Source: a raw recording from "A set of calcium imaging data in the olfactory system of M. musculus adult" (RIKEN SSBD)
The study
Two-photon GCaMP imaging of the living adult mouse olfactory system (sensory neuron cell bodies, their axon terminals in glomeruli, and mitral/tufted cells), comparing activity during nasal airflow and during odors at several dilutions. This is one recording of many, not chosen for what it shows.

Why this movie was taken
It is an octylamine 1:100 trial (odor and dilution inferred from the file label) in a tracheotomized mouse under artificial sniffing, one cycle per 0.6 s (inferred). Mitral/tufted cells carry GCaMP3 (brighter when calcium rises); that these are dendrites in glomeruli is inferred. Both panels show the same 509 x 24 µm strip, 0.66 µm per displayed pixel. Top: gray fluorescence, lightly smoothed. Bottom: dF/F against the mean of 48-53 s, 4 µm blur: black no change, red +30%, yellow +80%, white +150% or more, blue -25%, cyan -50%. 264 frames, 0.106 s apart, each the mean of 3 scans, cover 48.0-75.9 s of an 81 s recording. Exposure lasts 12 s; its time was not recorded, and onset near 55 s is inferred from signal timing in sampled trials of the series. No motion or bleaching correction; detector offset not subtracted. No breathing trace is available.

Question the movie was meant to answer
Does calcium signal in the strip change around the odor exposure, and if so where, when and in what direction?

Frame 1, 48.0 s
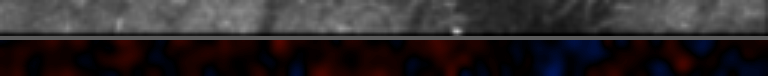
Mitral and tufted cells, the output neurons of the olfactory bulb, fill this strip with what are probably their apical dendritic tufts. In a glomerulus, these tufts receive glutamate from sensory axons that share one odorant receptor. Depolarization then opens calcium channels and NMDA receptors, and GCaMP3 brightens. Periglomerular, short-axon and granule cells inhibit the same neurons, so an odor can either raise their calcium or push it below the resting level. Artificial sniffing draws air through the nose every 0.6 s, and airflow alone can drive some sensory neurons mechanically. Octylamine, an amine likely to engage a subset of receptors, will test which glomeruli add to, or lose from, that ongoing activity.

At present the dendrites appear to be at their pre-odor level. Dense, evenly labelled neuropil, broken by a narrow dark seam that may be a border between glomeruli, fills much of the strip. Beyond a small bright spot lies a dim stretch crossed by fine processes, perhaps sparsely labelled tissue or the shadow of a vessel. Calcium departs only weakly and patchily from baseline. The lower patch in the dim stretch is weak evidence of inhibition, because low fluorescence there exaggerates noise. One frame cannot show whether activity follows the sniff cycle.

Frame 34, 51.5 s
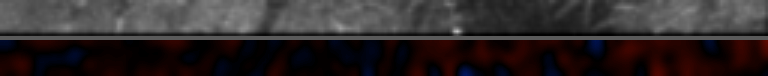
The mitral and tufted dendrites show no sustained rise or fall, but one group is already following the artificial sniff. In the dense neuropil beyond the dim stretch, calcium swells and sinks by a few percent about every 0.6 s, with crests near 50.2, 50.8 and 51.4 s. The present slight rise there, about 4-5%, is one such crest. Elsewhere the small departures change sign and place within about a second without this rhythm, and the dim stretch's lower patch from 48.0 s does not persist, so noise explains those better than inhibition.

A rhythm at the inferred sniff rate, confined to one territory and without matching sideways movement, probably reflects airflow-driven input. In other work, airflow alone activates sensory axons in about half of glomeruli, to differing degrees [PMC13116878]. A trace of ambient odor could do the same. GCaMP3's decay, about 0.2 s to half in cortical slices [PMC3465963], blurs each pulse without erasing it. Because this period also defines the baseline, any steady airflow-driven activity would still read as no change.

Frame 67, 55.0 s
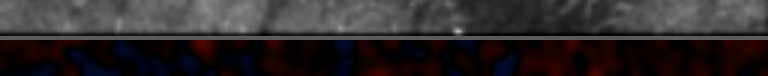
The mitral and tufted dendrites are still at their pre-odor calcium level, and no part of the strip shows a sustained response yet. In the dense neuropil beyond the dim stretch the small sniff-rate pulses continue, with crests near 52.0, 53.9 and 54.6 s, each a few percent and each followed by a dip. The rise at 51.5 s was therefore one beat of ongoing activity and not the start of a response. The rest of the strip lacks this rhythm. Much of it averages about 1% low around 53-54 s and recovers by now, a swing small enough for noise or slight axial movement.

If octylamine arrives near 55 s, as inferred, this state is expected. Odorant must still reach and dissolve in the mucus, and sensory neurons must convert receptor binding through cAMP into spikes before glutamate depolarizes these dendrites. GCaMP3 adds its own delay. This frame therefore cannot distinguish an odor not yet delivered from one not yet detected.

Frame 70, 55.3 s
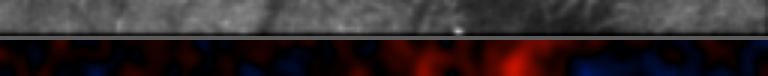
Mitral and tufted dendrites in one part of the strip have probably begun to respond to octylamine. Calcium there stays near baseline until 55.2 s, then rises within about 0.1 s by up to about 25% in the dim stretch beside the small bright spot, averaging nearer 14% across its oblique band, and about half as much in the adjoining dense neuropil. The patches are stronger and more coherent than the earlier flicker, while the rest of the strip is nearly unchanged. Such restriction fits glutamate release from sensory axons whose receptors bind the odorant, depolarizing the dendrites of one or two glomeruli together.

The dim stretch therefore probably contains responsive dendrites with low resting fluorescence, rather than only a vessel shadow, though its low baseline inflates the fractional change. The bright spot holds its place, arguing against a large sideways shift, but a brief axial movement remains possible. The slightly low values in the neuropil beyond the fine processes, about 2% on average, stay within that territory's sniff-rate swing and cannot yet be called inhibition. Persistence or repetition with sniffs would confirm the response.

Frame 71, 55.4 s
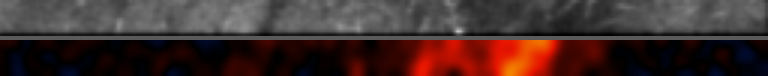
The responding mitral and tufted dendrites are still gaining calcium, so the rise that began at 55.3 s is building into a response rather than fading like the earlier flicker. In about 0.1 s the dim stretch has doubled, from at most about 25% to about 50% above baseline along its oblique band. The dense neuropil on the other side of the small bright spot has reached about 20-30%, with a weaker gap between them near the spot. The two zones rise together, probably because one volley of sensory-axon glutamate drives the tufts of one glomerulus or two neighbours. Continued calcium entry and GCaMP3's slow binding would both stretch the climb over several frames. A narrow streak nearer the seam is also up slightly, by about 5-15%.

The response ends fairly sharply among the fine processes, and distant neuropil stays near baseline, as expected of glomerulus-restricted input and less so of axial movement. The neuropil beyond the fine processes averages close to zero, so no inhibition is established there, although one frame cannot show whether its sniff-rate pulses continue.

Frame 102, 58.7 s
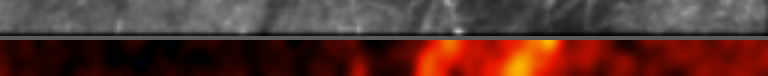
The early-responding mitral and tufted dendrites have passed their peak and settled into a sniff-modulated response, while a second territory is being recruited late. Calcium along the dim stretch's oblique band peaks near 85% above baseline around 56-57.5 s, then eases to about 60-65%. It now rises and falls by several percent with every 0.6 s sniff, a rhythm these dendrites lacked before 55.2 s, so each sniff of octylamine probably brings a fresh volley of glutamate. Adaptation, presynaptic inhibition or local interneurons could trim the peak. The band and the thin process leading to the bright spot are strongest, so individual dendrites probably carry much of the signal.

The dense neuropil beyond the fine processes, which pulsed with airflow before odor, stays flat for about 1 s after 55.3 s with its pulses faint. It then rises in small swells to about 15% by now. Its mean does not fall clearly below baseline, so a short-lived inhibition is possible but not shown. Less sensitive receptors, release from inhibition or lateral excitation could explain the late rise.

Neuropil at the strip's opposite end also answers briefly, reaching about 10% at 55.9 s and falling to a few percent, so activity across the seam is weak but not absent.

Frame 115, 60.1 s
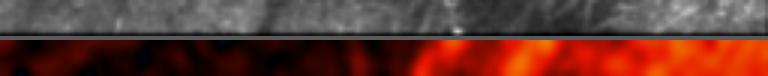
The late territory has become a strong response of its own. Mitral and tufted dendrites in the dense neuropil beyond the fine processes climb from about 15% to roughly 35-45% above baseline by now, and their raw fluorescence visibly brightens. The climb comes as a staircase, with steps near 58.6, 59.2 and 59.9 s, about one per sniff, so each sniff probably adds glutamate before calcium from the last has cleared. The end farthest from the fine processes leads by about half a second and the nearer neuropil follows. That order argues against calcium or transmitter simply spreading from the early territory, and fits a separate glomerulus with its own slower sensory input, perhaps from less sensitive receptors. Release from inhibition remains possible.

The early dendrites keep declining while pulsing with each sniff, the oblique band easing from about 60-65% to near 50%, so their drive is adapting or being restrained but has not stopped. A narrow streak in the quieter neuropil on their other side, up about 10-15% since 55.5 s, is perhaps a single responsive dendrite. Neuropil farther away is only about 3-6% up, so a strip-wide focus change is unlikely to explain the strong responses.

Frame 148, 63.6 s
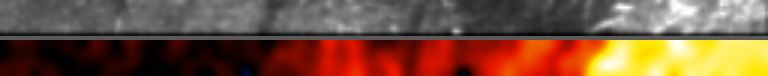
The late-responding mitral and tufted dendrites have become the strongest responders, while a third territory is now being recruited. In the dense neuropil beyond the fine processes, calcium doubles from about 40% to nearly 80% above baseline by roughly 61.5 s, then slows toward 100-130%. Its sharp edge at the fine processes supports a separate glomerulus. Growing sensory drive, probably with recurrent excitation among tufts sharing that glomerulus, could sustain the climb.

Between the dark seam and the early responders, the streak and the neuropil around it climb together from about 60.5-61 s, fastest around 62.5-63 s, to about 30% in the streak and 20% around it. Because it shares this climb, the streak probably contains dendrites of the glomerulus being recruited, though it alone was already slightly active. Neuropil across the seam stays within about 5% of baseline, strengthening the seam as a functional border and arguing against strip-wide movement.

The early territory eases to about 35-45% in its oblique band and 20-30% on the bright-spot side, still pulsing with the sniffs. Sensory adaptation or inhibition from the newly active glomeruli could explain this; both adapting and slowly building glutamate input have been seen in neighbouring glomeruli during one odor [PMC8059884].

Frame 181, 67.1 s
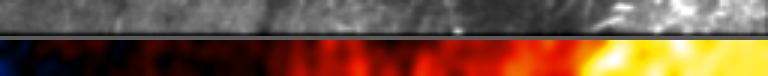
The mitral and tufted dendrites have reached a plateau: all three territories keep their raised calcium, and none has clearly recovered. The late territory holds at roughly 100-130%, with its brightest branches locally higher and its edge at the fine processes unchanged; it has slipped only a few percent since about 65 s. Continued sensory glutamate release, perhaps with recurrent excitation among its tufts, is probably balancing calcium extrusion and local inhibition.

Sniffing still shapes this plateau. The early and late territories both pulse every 0.6 s by a few percent, and the early one crests about 0.1 s before the late one in each cycle. Different odor and airflow drive, or different local circuits, could set such phases.

The early territory has nearly stopped declining, with its band near 40-50% and the bright-spot side near 20-30%, so adaptation or inhibition only partly reduced it. The small low patch beside the bright spot comes and goes, so it is poor evidence of inhibition. The third territory averages about 20%, near 30% in its streaks, a little below its crest at about 65 s. Across the seam, neuropil remains within about 5% of baseline, and a low patch at its far end is too new to call inhibition.

If odor began near 55 s, it should end about now, but no offset is visible yet.

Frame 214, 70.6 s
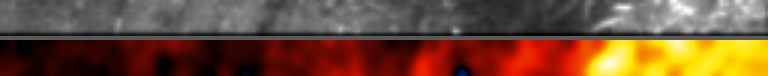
The mitral and tufted dendrites have just lost part of their drive, in a step that probably marks the end of the odor. Between about 67.3 and 68 s the late territory drops from about 100% to 83% above baseline on average, starting at its far end, and the early band falls from about 45% toward 30-35%. The third territory drops by about a quarter. GCaMP3 would follow within a fraction of a second, so the step probably reflects an abrupt loss of excitation near the inferred end at 67 s.

The late territory then barely changes for about 2.5 s, staying near 75-125% with its branch nearest the fine processes highest, so strong excitation persists without the full odor supply. The early dendrites' strong sniff pulses fade after the step, while the late and third territories keep pulsing every 0.6 s. Sniff-locked activity at a raised level favors continuing sensory drive, perhaps from octylamine lingering in mucus and swept by each sniff, over self-sustained activity alone. Airflow drive acting on more excitable dendrites is another possibility. Slight axial drift cannot produce this rhythm easily, and neuropil across the seam shows no matching drop.

The far-end low patch at 67.1 s is gone by 67.7 s, so it was not sustained inhibition.

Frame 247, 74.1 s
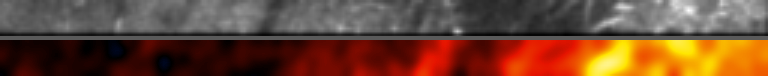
The mitral and tufted dendrites are recovering only partly and at different rates, so excitation still outlasts the inferred odor end by about 7 s. After holding until about 70.5 s, the late territory loses calcium at a fairly steady 4% of baseline per second, from roughly 75-125% to about 55-100% above baseline. Its far end, which led the climb, has fallen furthest, while the branch nearest the fine processes stays at about 100% at its brightest. Dendrites sharing one glomerulus could differ this way in inhibition or calcium clearance, or two input groups may overlap here.

The early territory has stopped falling and creeps up by a few percent, with its oblique band near 40% and the bands beside the bright spot near 30%. Relief from inhibition as the other territories weaken could do this, though slow axial drift is as likely for so small a change. The third territory fades to about 10%, its streak to about 15-20%.

The late and third territories still pulse with each sniff. GCaMP3 decay alone cannot explain such tails, and the pulses favor continuing sensory input, most simply from octylamine lingering in mucus.

Neuropil across the seam stays within about 5% of baseline with only transient low patches, so sustained inhibition is not evident.

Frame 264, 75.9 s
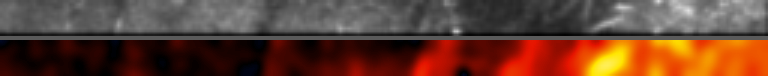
The mitral and tufted dendrites end the movie still excited, but the strongest responders are still recovering. The late territory keeps losing about 4% of baseline per second: its branch nearest the fine processes is near 90-100% above baseline at its brightest, most neuropil near 45-65%, and the far end is lowest, near 50%. Part of the last frame's sag is the trough of a sniff-rate pulse. The early territory shows little net change, with the oblique band near 35% and the bands beside the bright spot near 30%. Lingering octylamine with continued sensory release remains the likeliest support for the late tail, though slow axial drift could contribute to the early territory's steady offset.

The third territory's neuropil falls to roughly 5-8%, close to baseline, and its streak fades with it to about 10%. That shared decline, like their shared climb, supports one glomerulus.

Across the seam, low patches still come and go. The strip therefore shows regional, staggered and long-lasting excitation after the inferred onset, superimposed on sniff-locked activity that one territory already had, without convincing sustained inhibition.

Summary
Mitral and tufted cells receive odor-driven glutamate from sensory axons in glomeruli, while local interneurons limit their activity. GCaMP3 reports the resulting calcium in what are probably their apical tufts. From 48 to 55.2 s calcium had no trend, but the dense neuropil beyond the fine processes pulsed by a few percent with each 0.6 s sniff, probably from airflow. At 55.3 s calcium rose abruptly in the dim stretch and adjoining neuropil, peaked near 85% above baseline along the oblique band around 56-57.5 s, then eased to 35-45% by 63.6 s while pulsing with the sniffs. The neuropil that had pulsed before odor stayed flat until about 56.4 s, then climbed, in sniff-sized steps, to 100-130% by 63.6 s. A weaker territory near the seam joined from about 61 s. Neuropil across the seam changed by only a few percent, apart from a brief 10% rise at its far end at 55.9 s. Near 67.5 s calcium dropped in a step, then declined slowly and unevenly. At 75.9 s the late territory still stood at about 45-100% and the early band at 35%, whereas the third territory was nearly back. Staggered sensory input to different glomeruli probably explains this pattern.

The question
Yes: calcium rises after the inferred onset, strongly in some territories and barely in others. The movie answers where, when and in which direction clearly, but attribution to octylamine only partly. The 48.0 s frame shows baseline, 55.3 s the first focal rise, 60.1 s the late territory joining, 67.1 s the plateau, and 75.9 s incomplete recovery. A step down near 67.5 s, about 12 s after onset, matches the exposure length. No sustained decrease is convincing. Three repeat octylamine trials of the same strip show the same early and late territories and the same step, which argues against chance movement. Because onset was inferred from signal timing, 55.3 s cannot give a latency. The sniff rhythm before odor shows that one territory already follows airflow, but without a blank trial or breathing trace the airflow and odor parts cannot be separated.

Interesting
1. The early territory jumps within a few frames and then sags, whereas the late one starts over a second later and builds for about 7 s. Across the four trials the early jump always falls near 55.3-55.5 s, but the late half-rise ranges from about 59.5 to 61.4 s. Different receptor sensitivities, or release from inhibition, could cause this; similar adapting and building glutamate inputs are known [PMC8059884]. The timing is firm; the cause is a guess. Repeated dilutions, with sensory-terminal imaging of the same glomeruli, would test it.

2. The late territory follows the sniff before odor, and its pulses weaken for about 1 s when the early territory switches on, in all four trials. During odor the early territory crests about 0.1-0.2 s earlier in each sniff. The pre-odor rhythm and phase lead are firm; that the pause is lateral inhibition is a guess. A breathing trace, blank trials and local GABA blockade would test it.

3. Calcium stays raised about 9 s after the inferred odor end, far longer than GCaMP3 decay, and the late and third territories still pulse with each sniff. That favors lingering octylamine with sensory input over purely self-sustained activity. Persistence is fairly sure; its cause is not. Record odor delivery and sensory terminals, stop the sniffing after odor, and track focus.

